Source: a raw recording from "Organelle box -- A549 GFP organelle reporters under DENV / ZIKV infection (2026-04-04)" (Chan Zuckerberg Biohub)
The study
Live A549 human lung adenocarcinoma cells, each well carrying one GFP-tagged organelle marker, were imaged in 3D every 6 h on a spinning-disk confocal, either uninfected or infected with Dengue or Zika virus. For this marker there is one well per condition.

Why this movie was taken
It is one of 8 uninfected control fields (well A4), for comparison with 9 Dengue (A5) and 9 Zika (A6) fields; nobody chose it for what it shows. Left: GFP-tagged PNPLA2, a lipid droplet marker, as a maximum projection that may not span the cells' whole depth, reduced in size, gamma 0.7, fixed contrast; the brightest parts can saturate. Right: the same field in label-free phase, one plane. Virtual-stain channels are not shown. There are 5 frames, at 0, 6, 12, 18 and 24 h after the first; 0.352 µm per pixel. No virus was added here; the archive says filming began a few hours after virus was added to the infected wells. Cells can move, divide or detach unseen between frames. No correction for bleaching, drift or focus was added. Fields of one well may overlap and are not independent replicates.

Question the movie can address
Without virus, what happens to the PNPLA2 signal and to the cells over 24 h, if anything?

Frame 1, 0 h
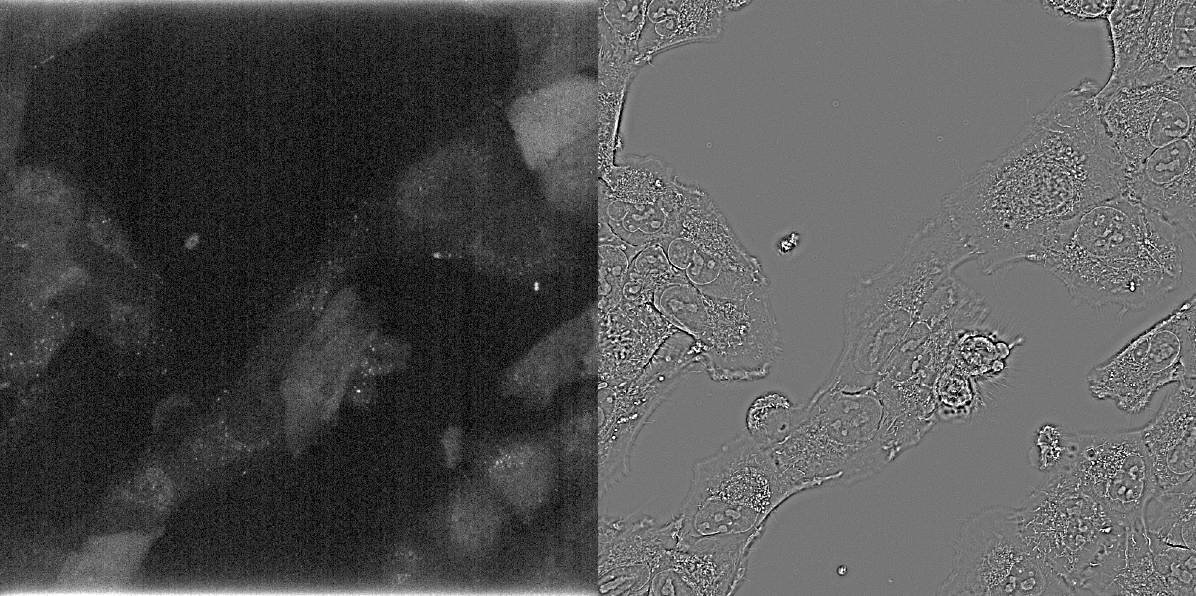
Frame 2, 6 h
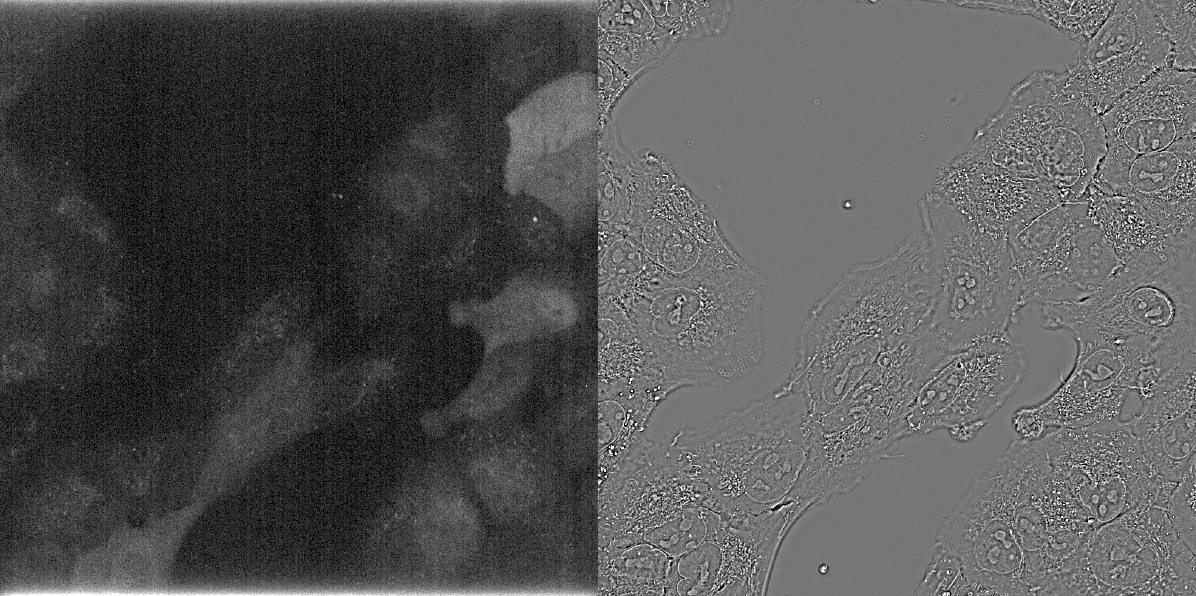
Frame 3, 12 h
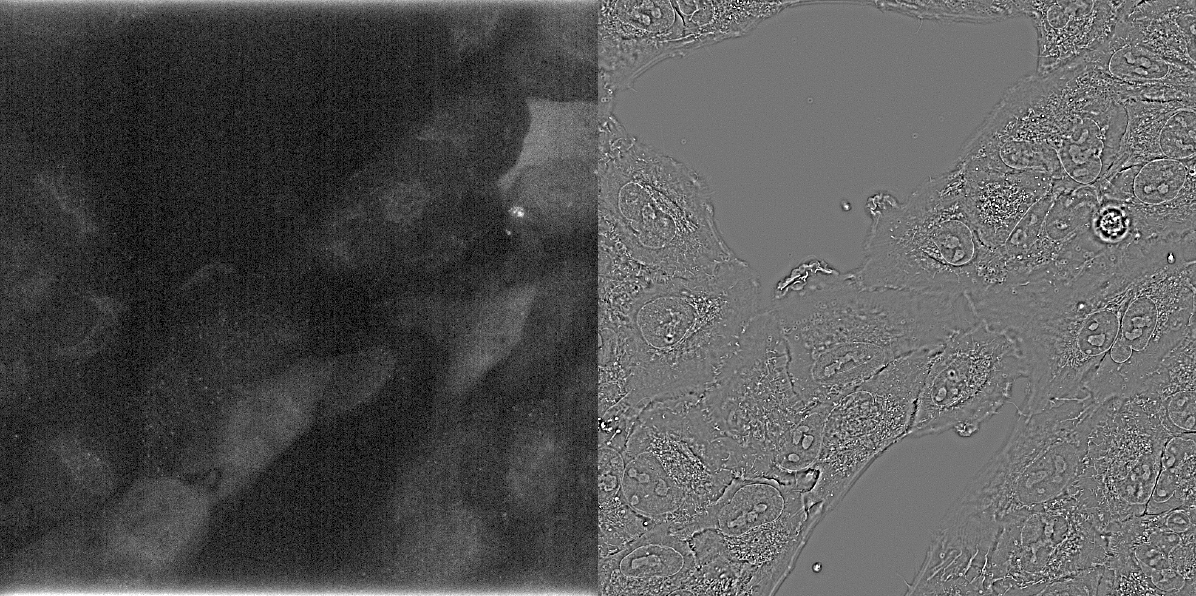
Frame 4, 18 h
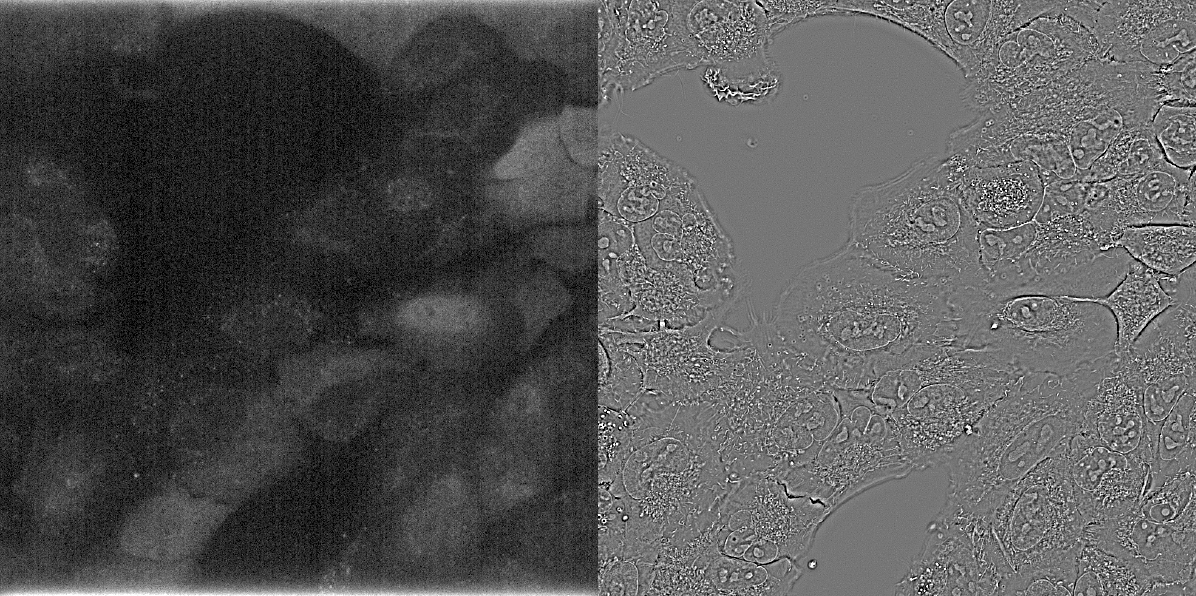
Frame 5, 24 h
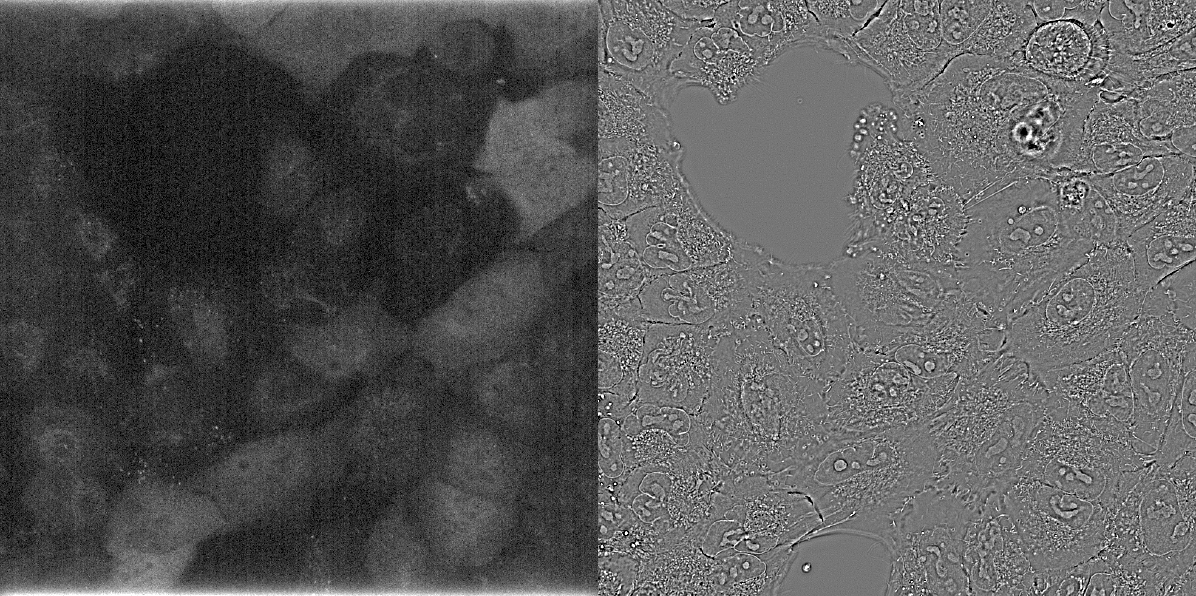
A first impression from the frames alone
PNPLA2 puncta drop early without virus and do not return, while haze holds. Seen: bright puncta, about 28 per 10,000 µm² of cell area at 0 h, fall to about 8 by 6 h and stay at 5 to 8, while typical diffuse haze is unchanged. The loss happens in one interval rather than gradually. Known: ATGL exchanges between cytosol or ER and droplet surfaces under CGI-58, G0S2 and perilipin control. Inference: small droplets may be used up as cells spread, or lipase may leave surviving droplets, for example after a medium or nutrient change at setup; a change in imaged depth could mimic either. It matters because an early fall in an infected well could be misread as a viral effect.

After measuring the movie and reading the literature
Fat-droplet marker spots thin out without virus
In all four uninfected fields examined, bright spots of a fat-droplet enzyme in lung cancer cells became sparser over 24 hours, to between a fifth and just under half of their starting density, and one field from each virus-treated well did the same; why is untested.

PNPLA2 (ATGL) is the lipase that starts the breakdown of stored fat. Here it shows as diffuse haze plus small bright spots, presumed to be enzyme on lipid droplets. The tests that would settle the cause (full stacks at matched depth, a lipid dye, tracked cells) cannot be run on these movies, so what follows is a confirmed trend without a shown mechanism.

Seen. In the main movie spot density goes 44, 14, 8, 13, 12 per 10,000 µm². Debris explains about 10 of 91 spots at 0 h, and the fall holds at four thresholds and inside the original cell area, 81 to 28 to 33. Cell-free areas give no spots in this movie, planted spots are recovered equally at all times, and positions do not repeat between movies.

Density is lower at 24 h in 4 of 4 uninfected fields (0.30, 0.61, 0.39, 0.21 of start) and in the one Zika and one Dengue field opened (0.39, 0.27). The sharp 6 h step is in 1 of 6 movies; the other five stand at 0.53 to 1.30 at 6 h. Fields share one well per condition.

Against a simple loss. Whole-field spot number falls in only 3 of 4 uninfected fields; one goes 45 to 47. Counts partly rebound in the main movie. Cell area grows 1.78-fold, so dilution contributes, though number inside the 0 h cell area falls in 4 of 4. Phase granules do not fall along with spots across fields, and only 10% of spots sit on one, albeit 2.7 times the expected share.

Could the processing have produced it? Uniform defocus, no: blur strong enough would widen the surviving spots visibly, and they are not wider. A maximum projection that misses part of the cell depth, possibly: in the main movie phase granules and mid-scale GFP contrast dip with the spots, which may explain its unusual step. Background offset drifts in several fields. Downsizing, gamma and 8-bit compression are the same in every frame; fixed contrast does not favour 0 h.

Untested. I favour ordinary droplet turnover or lipase release as cultures fill in, plus dilution (about 0.55, inference), over a depth effect (about 0.3). Consumption and release cannot be separated.

There is no source paper and the record is silent on feeding. The nearest paper opened, PMC6469922, reports droplet number drifting after replating in fibroblasts. What remains new is only this baseline drift of PNPLA2 spots in A549. It is useful as a control warning: in these six movies, a fall in spots is not specific to infection.

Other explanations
1. Projection depth: a z-shift or thin projection that misses some spots (about 0.3 as main cause). For: in the main movie phase granules dip with the spots (195/129/107/191/153) and mid-scale GFP contrast falls 11.0/9.9/7.8/9.0/8.9. Against: across the four uninfected fields spots do not track granules (rho 0.10, p 0.67); it would have to recur in six fields of three wells. Not excluded: a missing slice loses spots without blurring the rest.
2. Plain defocus blur (about 0.03). Simulated on frame 1 with noise restored, a blur that cuts 81 spots to 35 raises the 1-px/centre profile ratio from 0.37 to 0.60; the observed ratios after 0 h stay 0.37-0.40.
3. Dilution alone (about 0.08). For: uninfected 8 by 24 h (45 to 47 spots on 2.3-fold area). Against: whole-field number falls in 3 of 4 fields, same-region number in 4 of 4.
4. Lipase leaving surviving droplets versus droplets consumed: not separable here. Steady haze does not decide, as spots carry little of the signal (inference).
5. Bleaching, or a bleachable autofluorescent subset (about 0.04). Partial rebound and steady haze speak against GFP bleaching; autofluorescence not tested.
6. Noise, hot pixels: tested and rejected. Debris accounts for about 10 of 91 spots at 0 h.
7. Virus: not required, as the wells without it show the fall.

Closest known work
Nearest opened: PMC6469922 (passages): droplet number in NIH 3T3 replated at low density in 10% serum peaks at 24 h then slowly decreases. Same: droplet number drifts after replating without insult. Differs: synchronised fibroblasts, fixed and lipid-stained, rise before fall.
PMC9604479 (opened in passages): A549 contains droplets and relies on them for growth. Same: cell line. Differs: no time course, no PNPLA2.
PMC11721518 (opened in passages): GFP-ATGL exchange on droplets, limited by DFCP1. Same: protein. Differs: oleate-loaded U2OS/Hep3B, fed or starved.
PMC11166935 (opened in passages): label-free time-lapse; droplet number and size rise in SARS-CoV-2 infection but not in control U2OS. Differs: cell, virus, method.
PMC9497419 (opened in passages): droplets in H1299/H1563, not this trend.
PMC12621716 (opened, only a short record): flavivirus and cholesteryl-ester droplets.
PMC3669214 (not opened, abstract): ATGL droplet targeting.
Left as new: only the measured drift of PNPLA2-GFP spots in unperturbed A549 over 24 h, as a baseline for this dataset.

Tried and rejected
Rejected: hot pixels (coincidence test), noise (cell-free, inverted and planted spots), uniform blur (simulation), debris as the whole cause, newly covered area as the whole cause (same-region count), and the abrupt 6 h step as a general feature (1 of 6 movies).
Withdrawn from my first draft: 'background offset constant' (it drifts, e.g. 46 to 61 in uninfected 3 and 43 to 67 in the Zika field; only the noise SD, about 8.3-9, is steady). The profile-width argument alone is weak, because detection favours sharp spots, so I replaced it with the blur simulation. Phase band ratios are dominated by fine texture and noise and are not used as evidence of focus.
Not possible: cell-by-cell tracking at 6 h spacing. Literature searches on density, medium change and spreading found no direct match.

